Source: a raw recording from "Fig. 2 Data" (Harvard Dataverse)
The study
The authors characterise how long fluorescent proteins take to mature in living cells. This deposit is one time-lapse experiment on bacteria (E. coli, inferred) in an agarose microfluidic chip shared by three strains: mut1 and mut2 (inferred GFPmut1 and GFPmut2) and MG (inferred non-fluorescent MG1655 parent).

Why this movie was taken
It is one of 20 cropped tracks from that experiment, not chosen for a particular event; its exact use in the figure is not recorded. It shows strain mut2 in one track, 100 µm long and 1.2 µm deep, with flow gutters at the ends (layout inferred), in M9-based medium at a logged 34.5 (°C inferred). Promoter not recorded. Two panels show the same place and time: top, phase contrast (cells dark); bottom, GFP-channel fluorescence, including autofluorescence. 138 frames, 3 min apart (unit inferred), 0 to 411 min after imaging began; 0.099 µm per pixel. No stimulus or medium switch is recorded. Fluorescence is smoothed and background-subtracted per frame, with fixed contrast and no bleaching correction; uneven glow may remain. Loose cells outside the track may be another strain.

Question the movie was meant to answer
The record states none for this track; one can ask how the cells' growth, arrangement and GFP-channel brightness behave over time, and whether cells differ.

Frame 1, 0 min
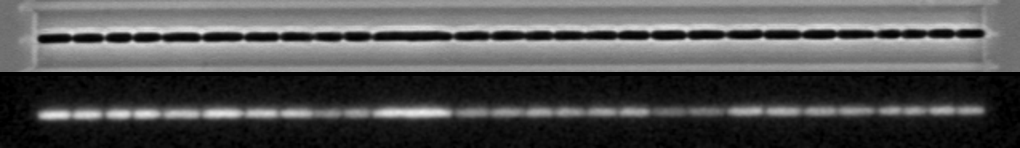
Rod-shaped bacteria, taken to be *E. coli*, are confined in an agarose track so narrow that they grow in single file. Nutrients from the M9-based medium can diffuse through the agarose. As each rod elongates and divides at mid-cell, the whole file should be pushed toward the open ends, where flow would carry off the surplus. Neighbours are therefore often sisters or cousins. GFPmut2 must fold and then oxidise its chromophore before it glows, so each cell's signal reports mature protein: synthesis and maturation balanced mainly against dilution by growth, plus some autofluorescence. With no recorded switch, the movie can test whether growth and brightness hold steady.

The track is already packed end to end with roughly 27 cells, most about 2.5–4 µm long, as expected of a dividing population with mixed cell-cycle ages. All of them glow, but unequally. One pair of adjacent cells toward one end is distinctly the dimmest, probably sisters that inherited similar GFP concentrations. One cell near the middle is about 8 µm long with no clear constriction. It has probably delayed division, although an unresolved septum is possible. It is among the brightest, level with several short cells near one end, so its length has not cost it GFP concentration: synthesis has kept up with its growth so far. One frame cannot show growth rate.

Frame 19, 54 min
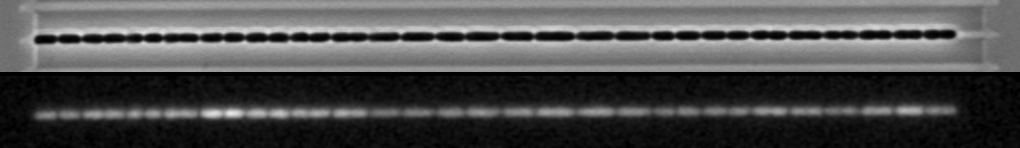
The cells are growing fast, and their growth drives the file one way. Displacement rises with distance from the end cell that stays put, as expected if every cell elongates and that end is blocked or otherwise held. Cells at the far end overhang the mouth by 45 min and are gone by 54 min, leaving the file slightly short of the exit.

The long cell was not arrested. It stretched from about 8 to nearly 13 µm in 18 min, faster than most of its neighbours, and by 24 min had split, probably into two normal-length cells flanking a still-long one. Septation had lagged while elongation continued. It dimmed by about a fifth as it stretched, as expected if dilution outran its GFP synthesis. Its descendants have all reached the exit and left, so today's brightest pair is another lineage, descended from cells near the held end.

Bright and dim patches travel with their lineages, consistent with inherited GFP levels. The remaining cells are about a fifth dimmer overall, and the end cell's own lineage has halved. Dilution outpacing synthesis probably explains this. Bleaching is unlikely to be the main cause, because neighbouring tracks of the same strain, imaged the same way, fade little or not at all over this hour.

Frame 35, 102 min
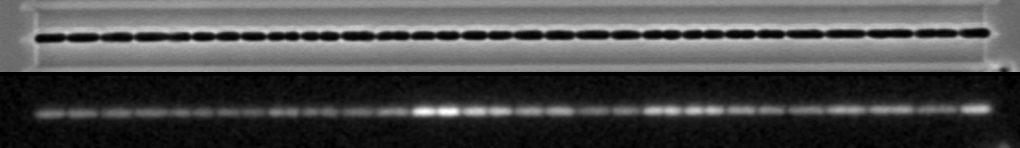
The cells keep growing exponentially, but not all at one rate: since 54 min the lineage at the held end has lengthened nearly 2.9-fold (doubling near 32 min), while others have only about doubled (doubling near 45 min). The end cell itself doubles in length, then divides between 87 and 93 min, and one daughter stays at that end. Growth repeatedly fills the file to the mouth, and intermittent losses there leave it short again, so cell number stays roughly steady.

The bright neighbours, similar until about 69 min, have diverged. Each has divided, but the daughters of the one nearer the blocked end are now the brightest cells, while their cousins are dimmer. Unequal dilution contributes, because the lineage that stays brightest has lengthened about 2.1-fold, its sister 2.5-fold and the fading cousins up to 3-fold. It is not the whole story: the brightest lineage's concentration rises while it doubles in length, so it has also accumulated more mature GFP, probably through random expression bursts remembered over generations. Lineages closer to the held end have faded further. Uniform bleaching could not produce the brightening; uneven illumination along the track remains possible.

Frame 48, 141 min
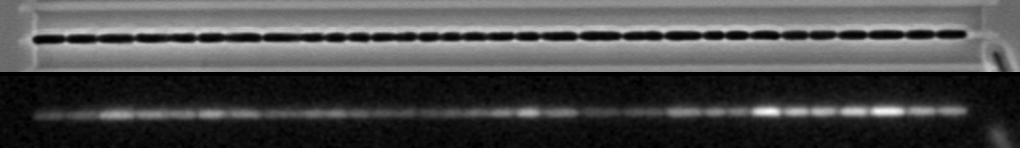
The file keeps turning over at the same pace. The end cell lengthens, divides between 120 and 129 min, roughly 33 min after its last division, and again leaves one daughter in place; the older bright lineage now lies near the mouth, where repeated losses offset growth.

Within that lineage, two similarly bright sisters part ways from about 114 min. One elongates, divides and dims, while the other seems to stay near 2.5–3 µm and remains among the brightest. This cell has probably slowed its growth, so its GFP is retained at higher concentration. Dilution is not the whole story, though. One cousin branch brightens while still elongating, which needs new mature GFP.

A cell third from the blocked end has also brightened, reversing the fading there. Lineages therefore gain and lose GFP at different times and places, favouring fluctuating expression over steady bleaching or a fixed illumination gradient.

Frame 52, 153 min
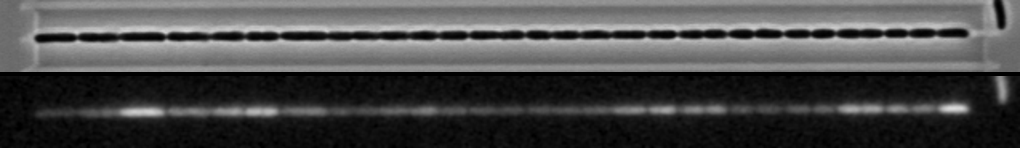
The file is exporting cells about as fast as it makes them. Growth moves a bright cell near the mouth from about 70 to 88 µm from the blocked end in 12 min, a doubling time of roughly 36 min. The six cells ahead of it leave one or two at a time, and by 153 min it is last in line. It has itself lengthened little, from about 2.7 to 2.9 µm, while the dimmer cell a few places behind lengthens by about 30% and divides.

The third cell from the blocked end now gives the clearest evidence for fresh expression. It stretches from about 3.2 to 4.3 µm and still brightens, so mature GFP accumulates faster than growth dilutes it; slowed growth cannot explain this. The sixth cell also brightens while lengthening, whereas a bright mid-track cell fades. These opposite trends again suggest lineage-specific fluctuations, probably in expression; maturation differences cannot be excluded. The end cell lengthens to about 4.2 µm without yet visibly dividing.

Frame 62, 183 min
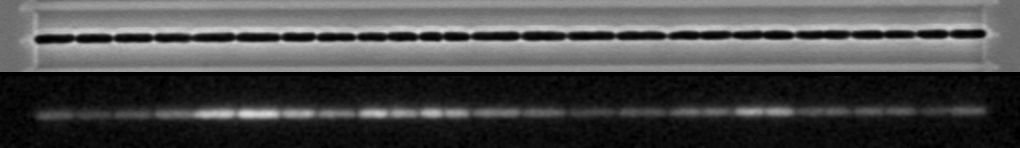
The cells nearest the blocked end divide almost in step, probably because they are close relatives. The first four become eight by 162 min, roughly 36 min after the end cell's last division, then lengthen without another visible split. Growth of about 1.8–1.9-fold in 30 min carries the previously bright groups out of the mouth, and by 177 min dim cells follow them there.

High expression now passes to new lineages. The bright third cell divides by 162 min, and its daughters, now fifth and sixth, each lengthen by more than half while staying among the brightest. The clone has nearly doubled in length, so it must keep supplying mature GFP to offset dilution. A mid-track cell also roughly doubles in length, brightens, and divides by 183 min.

The former sixth cell's descendants behave differently: they stay short and bright, their combined length rising only about 1.5-fold, so slower dilution probably helps. Brightness thus reflects growth and probably fluctuating expression, with different balances in each lineage.

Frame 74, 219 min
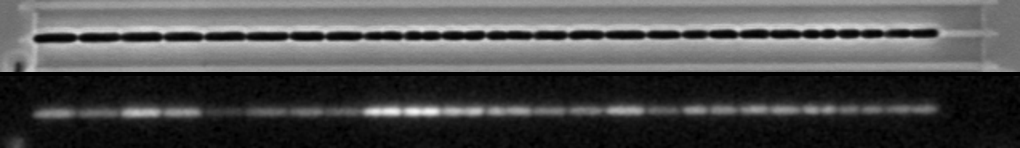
The file keeps doubling about every 36 min, and its lineages are separating in brightness even where growth is similar. The four cells nearest the blocked end lengthen, then become eight between about 195 and 201 min, one generation after their last shared round, so close kin still divide almost in step.

The second cell gives a cleaner case for renewed expression. It was dim, yet its two daughters are both brighter by 201 min, and by now their signal has risen about threefold while the clone lengthened about 2.2-fold. The neighbouring third cell's clone grows as much but stays dim. Growth dilution cannot separate these two; probably the second cell raised GFP synthesis around the time it divided, and both daughters inherited the products.

The two bright cells behind them have swapped rank. The former fifth cell's descendants brighten by about 30% over roughly 1.8-fold growth, while the sixth's dim by about a quarter over 2-fold growth. Slower dilution may help the first, but its rising concentration also needs new mature GFP. The end cell now outshines its sister. Losses at the mouth remove the older bright pair.

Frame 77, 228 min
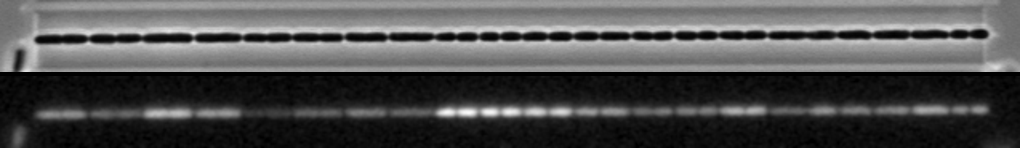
The eight cells nearest the blocked end are approaching division together: each lengthens about 1.2-fold, and waists appear in several, including the end cell, roughly 30 min after their last shared round. Their combined length rises from about 32 to 39 µm in 9 min, a doubling time near 32 min, close to earlier estimates. Growth fills the track by 222 min, and then about two cells leave per 3 min.

Bright and very dim members of this group grow equally well. Just behind them, the brightest pair is resolving into four short cells, which remain bright. This family lengthens only about 1.12-fold over the same 9 min, so the most fluorescent cells are also the slower growers; weaker dilution probably helps keep them bright, though a cost of high expression cannot be excluded.

The former sixth cell's dimming has partly reversed, but in only one branch. One probable daughter brightens by about a tenth by 228 min as it splits, while its sister fades slightly. The brightening branch lengthens a little less, about 1.16- versus 1.23-fold, which would only slow its fading; probably more GFP was made or matured there. The latest rise still needs confirmation in later frames.

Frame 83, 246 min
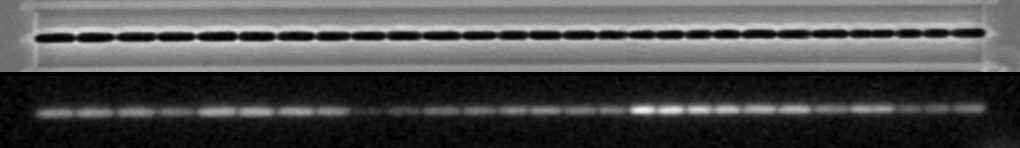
The group nearest the blocked end completes another nearly shared division. Its eight cells become sixteen by about 234–237 min, roughly 36 min after the last round, so kinship still keeps their cell cycles close. They then only lengthen. Together they stretch from about 39 to 58 µm in 18 min, a doubling time near 32 min, and the growth behind keeps expelling cells: four, including an older bright pair, leave between 240 and 243 min.

Daughters mostly keep their parent's GFP level. The dimmest cell yields two dim daughters, while its brighter neighbours' four daughters stay brighter despite similar growth, though slightly faded.

The four bright cells behind them lengthen only about 1.3-fold, so slower dilution probably helps them stay bright. Two fade more than the other two at similar growth, hinting at unequal synthesis.

The former sixth cell's brighter branch stays above its sister, but its recent rise does not last: it fades by about a fifth while lengthening about 1.35-fold. That is close to what dilution alone would give, so its extra synthesis was probably brief. Its sister grows slightly more, about 1.45-fold, yet fades less, so the gap between them narrows.

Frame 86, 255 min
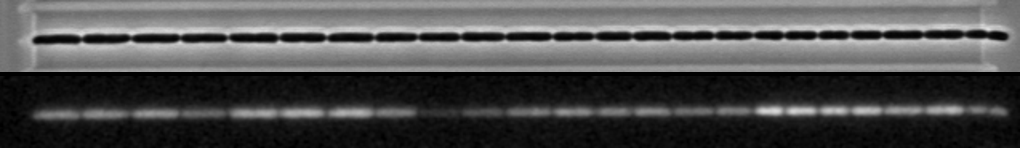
The sixteen cells nearest the blocked end are mostly between division rounds, adding length without completing a split, although the first shallow waists appear in about four of them by 255 min. Their combined length rises from about 58 to 71 µm in 9 min, again a doubling time near 32 min, while the mean cell lengthens from about 3.6 to 4.4 µm. Only 18–21 min have passed since their last division, so the scarcity of new septa fits the roughly 36 min rhythm. Their growth pushes out about five cells. The dim cell just inside the mouth divides before leaving, and by 255 min its outer daughter overhangs the exit.

The two dimmest cells grow about 1.2-fold, matching their brighter kin, so low GFP does not reflect unusually fast dilution now. The four brightest cells average only about 3.1 µm and lengthen about 1.15-fold, so slower dilution probably still helps them stay bright. Their slight fading suggests that synthesis is not fully offsetting growth.

Most inherited differences persist, but one lineage is switching up: beyond the dimmest cells, one of two probable sisters brightens by about a third while lengthening about 1.2-fold, which dilution cannot produce, so its GFP supply has probably risen.

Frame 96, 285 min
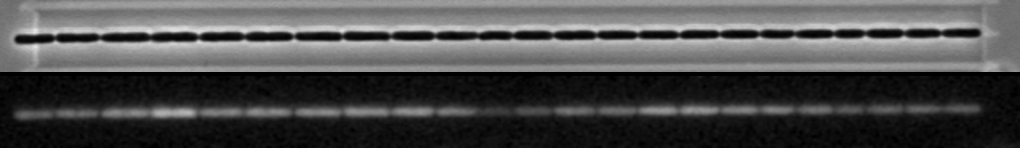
The file is now growing out of both ends, so the "blocked" end was never sealed: something, probably friction or a narrow exit, only held it back. Its long-standing end cell disappears between 261 and 264 min, about four more cells follow by 285 min, and another now overhangs that exit. The very dim sisters near mid-track barely move, because growth pushes relatives away on either side.

Most of the close kin divide together by 264 min, the rest by 270 min, roughly 30 min after their last round. One sister pair then lengthens about 1.6-fold in 21 min, a doubling time near 32 min, so losing the end cell did not slow growth.

Those sisters begin similarly bright, yet one becomes the file's brightest cell while both grow equally. A second pair, nearing the old mouth, parts even more sharply: between about 267 and 282 min one sister brightens by about two thirds while the other fades, although both lengthen about 1.3–1.4-fold. Dilution cannot separate either pair; probably fresh expression bursts did. The brightened sister of the second pair leaves by 285 min. The four older bright cells' clone is gone from that mouth by 276 min, leaving a dimmer file partly by export.

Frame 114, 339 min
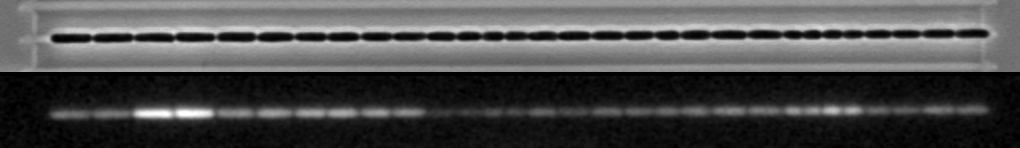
One cell has entered the clearest expression burst so far. A bright ninth cell from the formerly held end at 285 min divides by 303 min into two sisters that stay similar until 312 min. One then outshines the other by 321 min and becomes far brighter by 330 min, though both lineages roughly double in length by 339 min. Dilution, unequal partitioning or local bleaching cannot explain such a rise; probably GFP synthesis rose sharply, with maturation following. Its two daughters look equally bright, as expected from sharing one cytoplasm, although their signal now reaches the top of the display range, so a small difference or a further rise would be hidden.

Toward the other end, one of two short sisters also brightens by 321 min. Their clone lengthens only about 1.35-fold in 27 min, against 1.7–1.9-fold in neighbours, so slower dilution helps keep its four short cells bright, but the initial sister difference suggests new GFP too.

The dim sisters' lineages keep growing, one nearly tripling in 54 min (doubling near 36 min), while staying comparatively dim. Growth continues to empty both ends; the former brightest cell's daughters leave by 303 min.

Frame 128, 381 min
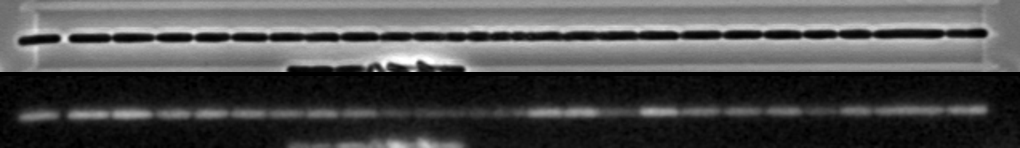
The burst lineage leaves by export, with no visible fading, although its signal sits at the top of the display range, where a modest decline would not show. Its surviving cell lengthens about 1.4-fold between 339 and 354 min, so heavy GFP production carries no obvious growth cost; one sister exits by 354 min, the other by 360 min. The four short bright cells toward the opposite mouth are gone by 366 min.

Fresh expression probably replaces them mid-track. One cell just past the dim lineages, where opposing growth leaves neighbours almost stationary, divides around 360 min; its clone lengthens about 2.4-fold by 381 min (doubling near 33 min) yet becomes among the brightest. Beyond it, two similarly dim probable sisters diverge after 366 min: both grow about 1.4-fold, but only one doubles in brightness, which dilution cannot explain.

Nearer that mouth, one cell reaches about 7 µm without a clear septum, so its division again lags growth.

Outside the track, cells appear by 363 min and accumulate, their front along the track lengthening from about 2 to 17 µm by 381 min, too fast for growth alone; probably they are pushed or swept in. They fluoresce like GFP-bearing cells, but their origin is uncertain.

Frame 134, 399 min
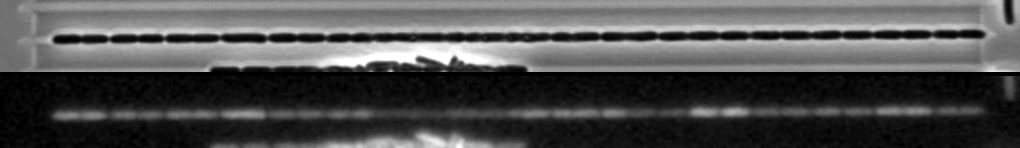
Growth and division keep exporting cells from both ends while expression differences persist inside. The long cell lengthens about 1.14-fold between 381 and 387 min and leaves by 390 min still without a clear septum, so delayed division did not slow it. Many cells toward both exits then divide by 396–399 min. A bent fluorescent cell lies just beyond one exit at 396 min, as one leaves the file there, and has gone by 399 min, consistent with flow carrying escapees off.

The sister that brightened after 366 min grows about 1.5-fold and divides into two equally bright daughters, now the brightest in the track, beside their still-dim cousins. The bright mid-track clone grows similarly but fades, so dilution alone cannot explain their difference; probably synthesis remains high in one and has fallen in the other. On the opposite side, one dim cell nearly doubles in brightness by 390 min while lengthening about 1.2-fold, whereas its equally dim sister beside it barely changes. Both lie near the crowd outside, so stray glow should affect them alike; renewed expression in one is more likely.

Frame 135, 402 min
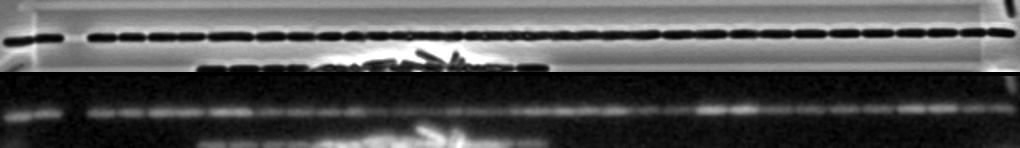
The file keeps growing at its usual pace, but two cells now separate from it at one mouth. The rest of the file lengthens about 1.06-fold in 3 min, a doubling time near 34 min. This moves its leading cell about 2.4 µm toward that mouth, while the two bright cells ahead move over 4 µm. Growth behind them cannot push across the gap of about 2.4 µm that opens, so they probably slid ahead on their own, perhaps drawn by gutter flow once the leading cell entered it. They still lie across the mouth, so they have not yet been carried off. Another cell appears obliquely in the gutter beside them, but its origin is unclear.

At the opposite end no cell leaves, and the last one now overhangs the exit.

The brightest sisters lengthen about 1.07-fold with no clear fading, and their dim cousins stay dim, so inherited differences persist. Outside the track, the cluster spreads about 1.1-fold, slightly faster than growth alone predicts, consistent with cells also being pushed or swept along.

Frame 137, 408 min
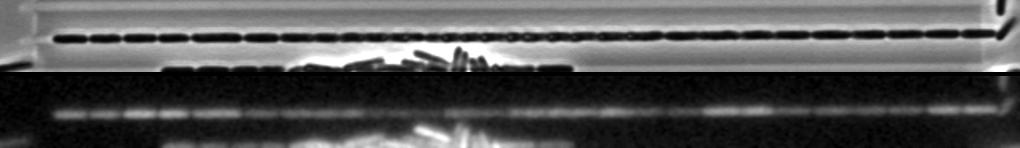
The file now seems to extend mainly near its ends. Between 402 and 408 min its outer stretches lengthen about 1.13-fold, close to a 34 min doubling, but the dimmer middle only about 1.04-fold. Local growth may have slowed, perhaps through compression or competition with the crowd outside, or tightly pressed poles may overlap, hiding growth. Phase-bright dots at several junctions there fit overlap but do not prove it.

The two cells that had slid ahead pause at the mouth while growth behind closes the gap by 405 min, and both are gone by 408 min, probably removed by flow.

At the opposite exit, two cells leave by 405 min, and oblique, dimly fluorescent cells in the gutter may include them. A brighter pair then advances about 1.9 µm to the mouth.

The brightest sisters lengthen about 1.13-fold with at most slight fading, so synthesis probably still offsets most dilution.

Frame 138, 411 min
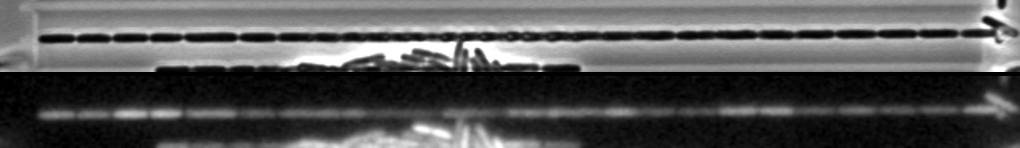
The file continues to grow out at both ends. Its leading cell at one end advances about 1.5 µm and reaches the exit without leaving. At the opposite mouth, the bright pair moves about 3 µm. The inner cell now occupies the mouth, while a similarly bright cell lies obliquely beside it in the gutter. That is probably its outer partner, turned aside once the track walls no longer aligned it, though a cell brought by flow is possible.

Mid-track cells lengthen only about 1.03–1.05-fold, against 1.07–1.10-fold farther out. The junction dots persist, so slower growth or pole overlap remains plausible, but 3 min cannot distinguish them.

The brightest sisters are still clearly above their dim cousins. Over the whole movie, division and export renew the file while its rhythm stays near 32–36 min. Brightness is passed through families, then shifts over generations, probably mainly through fluctuating GFP synthesis, with slower dilution helping in some lineages.

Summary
The *E. coli* cells form a self-renewing single file: every cell elongates and divides, and the combined growth pushes relatives out of the track. The typical doubling time is about 32–36 min, but lineages differ, from near 30 min to 45 min or more, and the brightest families tend to be the slower growers. Until about 261 min one end held its cell in place and export went the other way. That end cell left by 264 min, after which the file emptied from both ends and near-stationary mid-track cells became the source of the remaining families.

Close kin near the held end divided almost together around 162, 195–201, 234–237 and 264–270 min. Daughters usually inherited similar GFP levels, but lineages diverged over generations. Bright families arose, faded or were exported, with a particularly strong burst at 312–330 min. The signal reflects mature GFP, balanced by synthesis, maturation and growth dilution, plus autofluorescence. Fluorescent cells crowded beside the track from 363 min, and mid-track extension slowed from about 399 min.

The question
Partly answered. Growth, order and turnover are clear: the track stays almost filled with rods in single file at 0, 153, 246 and 381 min, and typical doubling changes little until a local slowing from about 399 to 411 min.

Cells clearly differ in brightness. Unequal growth explains part of this: at 54–102 min the brightest lineage lengthened about 2.1-fold while its fading cousins lengthened up to 3-fold. It cannot explain all of it, because dim sisters at 246 min grow like brighter kin, and sisters with similar growth diverge at 264–285, 312–330 and 366–381 min. Fluctuating synthesis is the likely cause. The file's mean falls by about 40% from 0 to 153 min and then wavers. Two other tracks of the same strain in the same field show no such decline, so bleaching is unlikely to be the main reason; changing lineages and export are more likely. GFP-free parent cells on the same chip read only about a tenth to a fifth of this file's mean, so autofluorescence matters mainly in the dimmest cells. Those parents also double in about 32–38 min, so GFP brings no obvious average growth cost. The movie cannot measure maturation time, because synthesis is never stopped.

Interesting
1. GFP sometimes rises sharply in one sister (267–282 and 312–330 min). This could be a transcriptional burst or a plasmid copy-number change. The divergence is certain, its cause is not, and the later burst's peak is hidden because its signal reached the display ceiling. A second reporter, mRNA imaging and plasmid counting would test it.

2. Long cells near 0 and 381 min delayed a visible septum without slowing elongation, so division timing can uncouple from growth. I am fairly sure of the growth, less so of the septum. Labelled FtsZ, membrane and DNA could separate late ring assembly, delayed chromosome segregation and an unresolved septum.

3. Mid-track cells beside the outside crowd extend less from about 399 min, with bright dots at their junctions: the stretch lengthens only about 1.1-fold in 12 min, where about 1.25-fold would be usual. Compression, nutrient competition or overlapping poles could explain this. The slower extension is fairly clear, its cause is not. Longer imaging, membrane-labelled z-stacks, and tracks with and without crowds, at varied nutrient supply, would distinguish them.

